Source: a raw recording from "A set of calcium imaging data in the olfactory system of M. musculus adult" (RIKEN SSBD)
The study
Two-photon GCaMP imaging in living adult mice of sensory neurons, their axon terminals in glomeruli, and mitral/tufted cells. The collection compares activity during nasal airflow (natural breathing, artificial sniffing or continuous flow) and during odors at several dilutions.

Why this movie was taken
It is one odor trial of many. GCaMP3 (brighter when calcium rises) reports mitral/tufted cells, inferred to be dendrites in glomeruli, in a tracheotomized mouse. Inferred: benzaldehyde 1:100 and artificial sniffing, one cycle per 0.6 s. Exposure lasts 12 s; its times are not recorded, but onset is estimated at about 55 s, so the end would be near 67 s. Both panels show the same 211 x 32 µm strip, 0.66 µm per pixel. Top: fluorescence, fixed contrast. Bottom: dF/F against 48-53 s, blurred 4 µm: black no change, red +30%, yellow +80%, white +150% or more, blue -25%, cyan -50%. Detector offset is not subtracted. 273 frames, 0.103 s apart (each the mean of 3 scans), cover 48.0-75.9 s of an 81 s recording. No motion or bleaching correction; no printed clock.

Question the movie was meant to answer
Does calcium change around the odor exposure, and if so where, when, in which direction, and with any relation to the sniff cycle?

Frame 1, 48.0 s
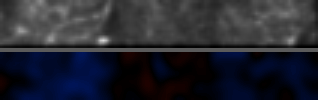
Mitral and tufted cells, the output neurons of the olfactory bulb, each send a primary dendrite into one glomerulus, where its tuft receives glutamate from sensory axons that share a single odorant receptor. Periglomerular and short-axon cells inhibit these tufts, so an odor can raise calcium in one glomerulus and lower it in its neighbor. GCaMP3 reports the calcium that enters with spikes and synaptic input, though it is too slow to resolve single spikes. Because the mouse breathes through its trachea, nasal airflow is set by the artificial sniff, and in other work airflow alone can drive sensory neurons, some of which are mechanosensitive. The trial asks what benzaldehyde adds to that rhythm.

No odor is expected yet, and the cells are at rest or following airflow. Fine, curving processes, probably dendritic branches, fill the neuropil at one end of the strip; a dark gap separates them from a dimmer middle stretch, and textured neuropil resumes at the other end. These may be two or three glomeruli, but their borders are uncertain. Calcium in both end regions sits slightly below its 48-53 s mean while the middle is at or slightly above it. That could be a trough between sniffs, but one frame cannot distinguish this from noise or slight tissue movement.

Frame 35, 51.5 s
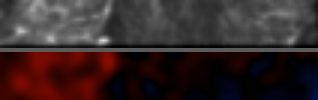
The dendritic tufts in the finely branched end region gain and lose calcium together about every 0.6 s, before the estimated odor onset. Their dF/F swings by roughly 14% from trough to peak on each cycle, usually from about 10% below the reference mean to 5% above it, and the two largest peaks, 11-13%, come at 50.8 and 51.4 s. The swing largely stops at the dark gap: the middle neuropil changes by only about 2%, and the far neuropil flickers weakly without a clear rhythm. This supports a separate compartment, probably one glomerulus whose mitral and tufted cells share sensory input.

The period matches the inferred artificial sniff, so each rise is probably a volley from sensory neurons driven by that sniff. In other work, moving air without odor locks sensory neurons and bulb output cells to the sniff rhythm, partly through mechanosensation [PMC7378796]. The low level in the first frame was therefore a trough between sniffs. Branches shift by only about 0.1 µm with the cycle and the other compartments do not share it, so tissue movement is an unlikely cause. The two larger peaks may reflect spontaneous variation in excitability.

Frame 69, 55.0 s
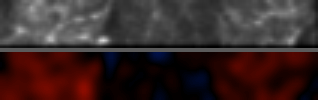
The finely branched tuft keeps following the sniff rhythm, and its rise at 55.0 s is one more sniff peak, to about 9%. The earlier rise was not an isolated event: peaks return near 52.0, 52.5, 53.1, 53.7 and 54.4 s, each separated by a trough 3-12% below reference. These peaks are lower, about 2-5%, so each sniff excites the tuft but not equally. The middle neuropil stays near its reference and shows no clear rhythm.

The far tuft rises at the same time, to about 7%, after sitting 4-8% low from 54.0 to 54.8 s. It made a similar single rise to about 6% at 52.6 s, but its fluctuations follow no reliable sniff rhythm. It is therefore probably a second glomerulus with its own input, less sensitive to airflow.

This joint rise could be the first benzaldehyde, since onset is estimated near now, or ordinary pre-odor activity. Its size favors neither: both tufts have reached this level before. Thin dendrites in the far tuft also look crisper, so a focus shift could contribute. A rise that persists or grows would strengthen the odor reading.

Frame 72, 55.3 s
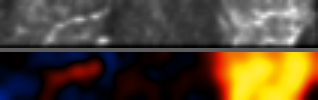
The mitral and tufted cells of the far glomerulus are now strongly excited. Their tuft stood at roughly 7-13% through 55.2 s, then rose to about 80% across nearly its whole extent by 55.3 s, one frame later. The branches brightened in place and the middle neuropil stayed flat, so movement is an unlikely cause. Such a synchronous jump fits a volley of glutamate from the shared sensory axons, probably amplified by tufted-cell bursting and dendrite-to-dendrite excitation. It begins about 0.4 of a cycle after the other tuft's last sniff peak, and three repeat trials show the jump at nearly the same phase. Its size and timing favor benzaldehyde arriving with a sniff, or a valve timed to the sniff.

The finely branched tuft falls back to reference by 55.2 s, but that is its ordinary decline between sniffs, so the slight dip there is not evidence for inhibition. One long curved process crossing it brightened along its length in the same frame as the far tuft. It is probably a dendrite of an odor-excited cell, perhaps one whose tuft lies in another glomerulus, since the tuft around it did not respond.

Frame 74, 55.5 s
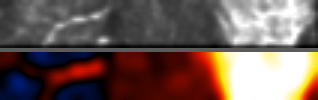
The mitral and tufted cells of the far glomerulus keep loading calcium: their tuft climbs from about 80% above reference to about 130% at 55.4 s and at least 150%, the top of the scale, across most of it by 55.5 s. The climb fills less than half a sniff cycle, consistent with sustained firing after one odor-laden sniff, though GCaMP3's lag would also prolong a brief burst. Branches brighten in place, and the sharp contrast with the other glomerulus fits receptor-specific input.

The middle neuropil, flat until 55.3 s, rises roughly 10%. Its gradient toward the active tuft suggests scattered or out-of-focus light, but the rise also reaches the far side, so weak local excitation is possible.

In the finely branched glomerulus, the curved process strengthens to about 20-30% and holds, while the tuft around it stays at or slightly below reference. One cycle earlier the same tuft was already climbing to its sniff peak, so that climb now appears to be missing. The odor may be suppressing its airflow response, by less sensory release or by inhibition from active neighbors. The branches stay in place to within about half a micron, so a focus shift is a weaker explanation.

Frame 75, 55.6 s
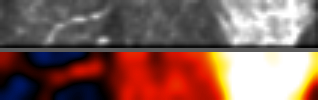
The middle neuropil now responds in its own right: its calcium rises from roughly 10% to 25-30% above reference within one frame, about 0.3 s (half a sniff cycle) after the far tuft jumped. The rise is as strong beside the dark gap as near the active tuft, with a weaker band between. That weakens my earlier suggestion of scattered light, as does the far tuft's fluorescence, which barely changes, although its top-of-scale signal could hide further growth.

The middle stretch is therefore probably a third glomerulus, or part of one, whose mitral and tufted cells are excited later and more weakly. Lower receptor affinity for benzaldehyde could delay its sensory input; slower mitral-cell recruitment or excitation from out-of-focus dendrites would look similar.

The rise stops at the gap. In the finely branched glomerulus, the curved dendrite stays near 20-30% and the low patches beside it persist, so the response remains selective by compartment.

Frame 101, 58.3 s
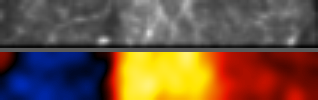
The active zone shifts from the far glomerulus to the middle one, although the estimated odor period continues. The far tuft stays near the top of the scale until about 56.6 s, eases to roughly 100% by 57.3 s, then drops to about 40% and below 20% over the next second. Its mitral and tufted cells have probably almost stopped firing, through sensory adaptation, transmitter depletion or feedback inhibition; GCaMP3 decay smooths the fall.

The middle tuft is driven sniff by sniff. Its calcium peaks at about 75% at 55.8 s, 115% at 56.4 s, 117% at 56.9 s, 97% at 57.5 s and 89% at 58.2 s, one peak per 0.6 s cycle, with troughs 10-30% lower. The first two sniffs build the response and later ones excite less. That rhythm, with its own branching dendrites brightening, confirms a separate glomerulus and rules out scattered light as the main source.

The finely branched tuft loses most of its own rhythm: its swing falls from about 14% to 3-4%, and it settles about 10% below reference as the curved process fades. This is more than a lower baseline: airflow input is no longer exciting the tuft effectively. Lateral or presynaptic inhibition could do this. In other work, suppressed mitral and tufted calcium nearly always comes with reduced glutamate input [PMC8059884].

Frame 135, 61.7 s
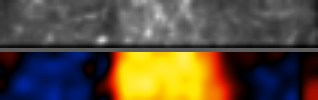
The middle glomerulus now carries the odor response alone, re-excited by every sniff. Its mitral and tufted cells peak at roughly 70-85% above reference about every 0.6 s and fall to 50-65% between peaks, around a mean near 67% for over 3 s. The repeated falls show that GCaMP3 can follow a partial decline between sniffs, so each peak needs new calcium entry. The dip near 59.7 s is one of these troughs, not a slow sag.

The far tuft finishes its collapse, from just under 20% to near 5% by 58.9 s, then settles a few percent below reference, with no clear sniff rhythm. Its cells have lost their net excitation while odor presumably continues. Perhaps its receptors bind benzaldehyde more tightly, driving sensory neurons hard and adapting them sooner; lasting periglomerular inhibition would look similar. The slight undershoot resembles its pre-odor lows and comes with about 1 µm of tissue drift, so it is weak evidence for inhibition.

The finely branched tuft stays about 10% low, with a sniff swing of only 4-6% against about 14% before the odor. The lost rhythm began before the drift and supports suppression of its airflow response more than bleaching or focus does. What remains peaks about 0.2 s before the middle tuft, so the two glomeruli follow the sniff at different phases.

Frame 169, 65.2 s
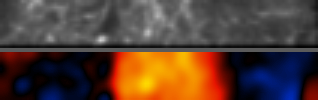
The middle glomerulus gradually loses drive, although benzaldehyde is estimated to continue until about 67 s. Its mitral and tufted cells still peak with every sniff, but the peaks fall from about 80% above reference at 61.7-62.4 s to 60-70% by 63.6-65.3 s, and the troughs reach 47-50%. The swing stays near 20%, so sniffs continue to deliver input while the mean excitation sinks by about 10%. Slow sensory adaptation or growing feedback inhibition, weaker than in the far glomerulus, would explain this.

The finely branched tuft moves the other way. Its mean lifts from about 10% below reference to within a few percent of it, and its sniff swing regrows to about 8%, with one larger peak of 8% at 64.6 s. Recovery of the rhythm together with the level points to airflow input becoming effective again, probably as inhibition wanes or as its sensory axons recover release. Bleaching cannot explain it, and focus drift would not restore a rhythm selectively. The far tuft stays 7-10% low without a rhythm, so the recovery is not shared.

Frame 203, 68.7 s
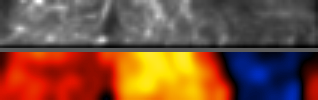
The mitral and tufted cells of the middle glomerulus change their mode of firing near the estimated odor offset. Until 66.9 s their calcium swings with every sniff, between about 42% and 65%. It then climbs from 43% to nearly 80% by 67.5 s, skips the next deep trough and stays near 70-80%, with its sniff swing reduced from about 20% to below 10%. Excitation that arrived in pulses has become nearly continuous. The change comes 12 s after the far tuft's jump, the length of the exposure, and three repeat trials show it at the same delay, so it is probably tied to odor offset.

The finely branched tuft regains its full rhythm in the same second. Its sniff peaks rise from 2-4% to 17% at 67.6 s, 29% at 68.2 s and 27% at 68.7 s, beyond any pre-odor peak, with troughs between them. Sniff-driven input is effective again and stronger than before, or rides on rebound excitation.

Falling benzaldehyde could release sensory neurons from adaptation or depolarization block, or lift bulbar inhibition; a change in airflow at valve switching could look similar. The middle tuft's fade was reversible, so its cells were not exhausted. The far tuft stays about 10% low, so the drive is selective.

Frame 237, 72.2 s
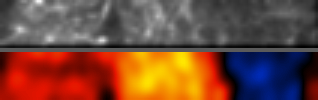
The mitral and tufted cells of the middle glomerulus stay excited about 5 s after the estimated odor offset, almost independently of the sniffs. Their calcium eases from about 70% above reference to 52-57% by 71.3 s, then recovers to about 62-64%. Any sniff swing is now 3-5%, against about 20% during the odor. This tonic level cannot be slow GCaMP3 decay, since the same tuft fell by 15-20% within each sniff during the odor. Calcium entry therefore continues, through persistent sensory firing, residual odor or recurrent dendritic excitation. In other work, some glomeruli receive glutamate that rises tonically or returns slowly after the odor ends [PMC8059884]. Odor carried in by each sniff should have kept the rhythm, so residual odor alone fits less well.

The finely branched tuft is re-excited with every sniff. Its calcium peaks at about 20-33% every 0.6 s and falls to 8-14% between peaks, a swing slightly larger than before the odor, on a baseline about 20% higher. The middle tuft does not share these swings, so the two glomeruli are not following one common drive.

The far tuft stays 10-15% low throughout, compatible with lasting suppression, bleaching or focus drift.

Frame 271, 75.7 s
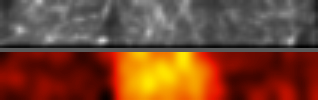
The far glomerulus's mitral and tufted cells make two brief returns of calcium after about 15 s of low signal. Their tuft stays roughly 10% below reference through 74.9 s, rises to about 4% above it at 75.1 s, falls back to 5% below by 75.5 s, and reaches about 14% above at 75.7 s, with thin branches reappearing across it. The two rises are one sniff cycle apart, but two are too few to show a rhythm. This reversal makes bleaching an unlikely main cause of the long dip. Inhibition may be lifting, or sensory drive returning as receptors recover from adaptation; the crisper branches leave a focus shift possible.

The finely branched tuft keeps its drive. It peaks at 25-30% with each sniff and falls to 9-15% between peaks without weakening, and both 75.1 and 75.7 s fall in troughs. The far tuft's rises therefore come between its peaks.

The middle tuft holds near 55-67% with little sniff rhythm, almost 9 s past the estimated odor offset. Its cells are probably still being excited, by persistent sensory firing, self-sustaining activity or residual odor.

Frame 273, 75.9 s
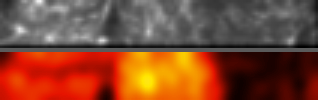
The mitral and tufted cells of the finely branched glomerulus answer another sniff: their tuft climbs from about 13% above reference to 25% at 75.8 s and 30% at 75.9 s. The rise fills only a third of a cycle, and the branches brighten in place. It arrives on the schedule of the preceding peaks, about 0.6 s after the one near 75.4 s, and reaches the same height, so it is part of a steady sniff-locked drive, not a new event. It again stops at the dark gap.

The middle tuft eases only slightly, to about 60%, so it does not share this volley and remains in its nearly continuous, weakly rhythmic state. The far tuft slips from about 14% to 6% in 0.2 s, so its second return is as brief as its first, and a small focus change may contribute. The three glomeruli end in different states: one follows the sniff, one is tonically active and one is near its reference.

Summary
Mitral and tufted cells send dendritic tufts into glomeruli, where sensory axons sharing one receptor excite them and local interneurons inhibit them. GCaMP3 calcium here probably shows three glomeruli. Before odor, the finely branched tuft swings by about 14% every 0.6 s, the inferred sniff period, so airflow alone probably drives it; the other two show no clear rhythm. At 55.3 s the far tuft jumps to about 80%, and it reaches at least 150% by 55.5 s. The middle tuft follows about 0.3 s later and builds over two sniffs to about 115% (56.4-56.9 s). The far tuft collapses by 58.9 s. The middle tuft then pulses by about 20% with each sniff, around a mean that falls from 67% to 55%. Meanwhile the finely branched tuft sits about 10% low and its sniff swing falls to 3-4%, recovering to about 8% by 65 s. At 67-67.5 s, 12 s after onset, the middle tuft turns nearly tonic at 70-80%, later 55-65%, and the finely branched tuft resumes full sniff swings up to about 30%. Adaptation, inhibition and recurrent excitation could shape these time courses, but calcium alone cannot separate them.

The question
Yes. Calcium changes around the exposure, by compartment: the far glomerulus rises strongly but transiently (55.3-58.3 s), the middle one rises later and stays high (55.6-75.9 s), and the finely branched one dips during the odor and rises after about 67.5 s. The far jump, the middle switch 12 s later and the suppressed rhythm recur in three repeat trials, so attribution to the odor exposure is strong, although its times are inferred. The far tuft's 10% undershoot is weaker evidence: it is absent in two repeats, and the tissue drifts by about 1 µm.

Calcium also follows the sniff cycle. The finely branched tuft is locked before and after odor and weakly during it; the middle tuft is locked mainly during odor and peaks about 0.2 s later in the cycle; the far tuft shows no clear locking. The far jump begins at nearly the same sniff phase, about 0.4 cycle after the finely branched peak, in all four trials. No airflow trace is available, so phase relative to inhalation is unknown.

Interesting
1. Odor suppresses the airflow rhythm of a glomerulus it does not excite: the finely branched tuft loses about three quarters of its sniff swing from the first odor sniff. Lateral inhibition, presynaptic inhibition of its sensory axons, or odor acting directly on its receptors could do this. I am confident in the effect, not the cause. Imaging its sensory axon terminals would separate input from bulbar processing.

2. The middle glomerulus changes from sniff-locked pulses during odor to nearly tonic activity afterward. Persistent sensory firing or recurrent excitation fits better than odor still carried in by each sniff. My confidence in a link to offset is high, because the delay is 12 s in every trial; an airflow change at the valve is not excluded. Blank-air trials and varied odor durations would test it.

3. One curved process crossing the finely branched glomerulus brightens with the far tuft at 55.3 s and fades by about 57.5 s, in contrast to its surroundings, and it does so at odor onset in three repeats. It probably belongs to an odor-driven cell whose main tuft lies elsewhere. I am less sure that it is a mitral or tufted cell; tracing it to its soma would test this.

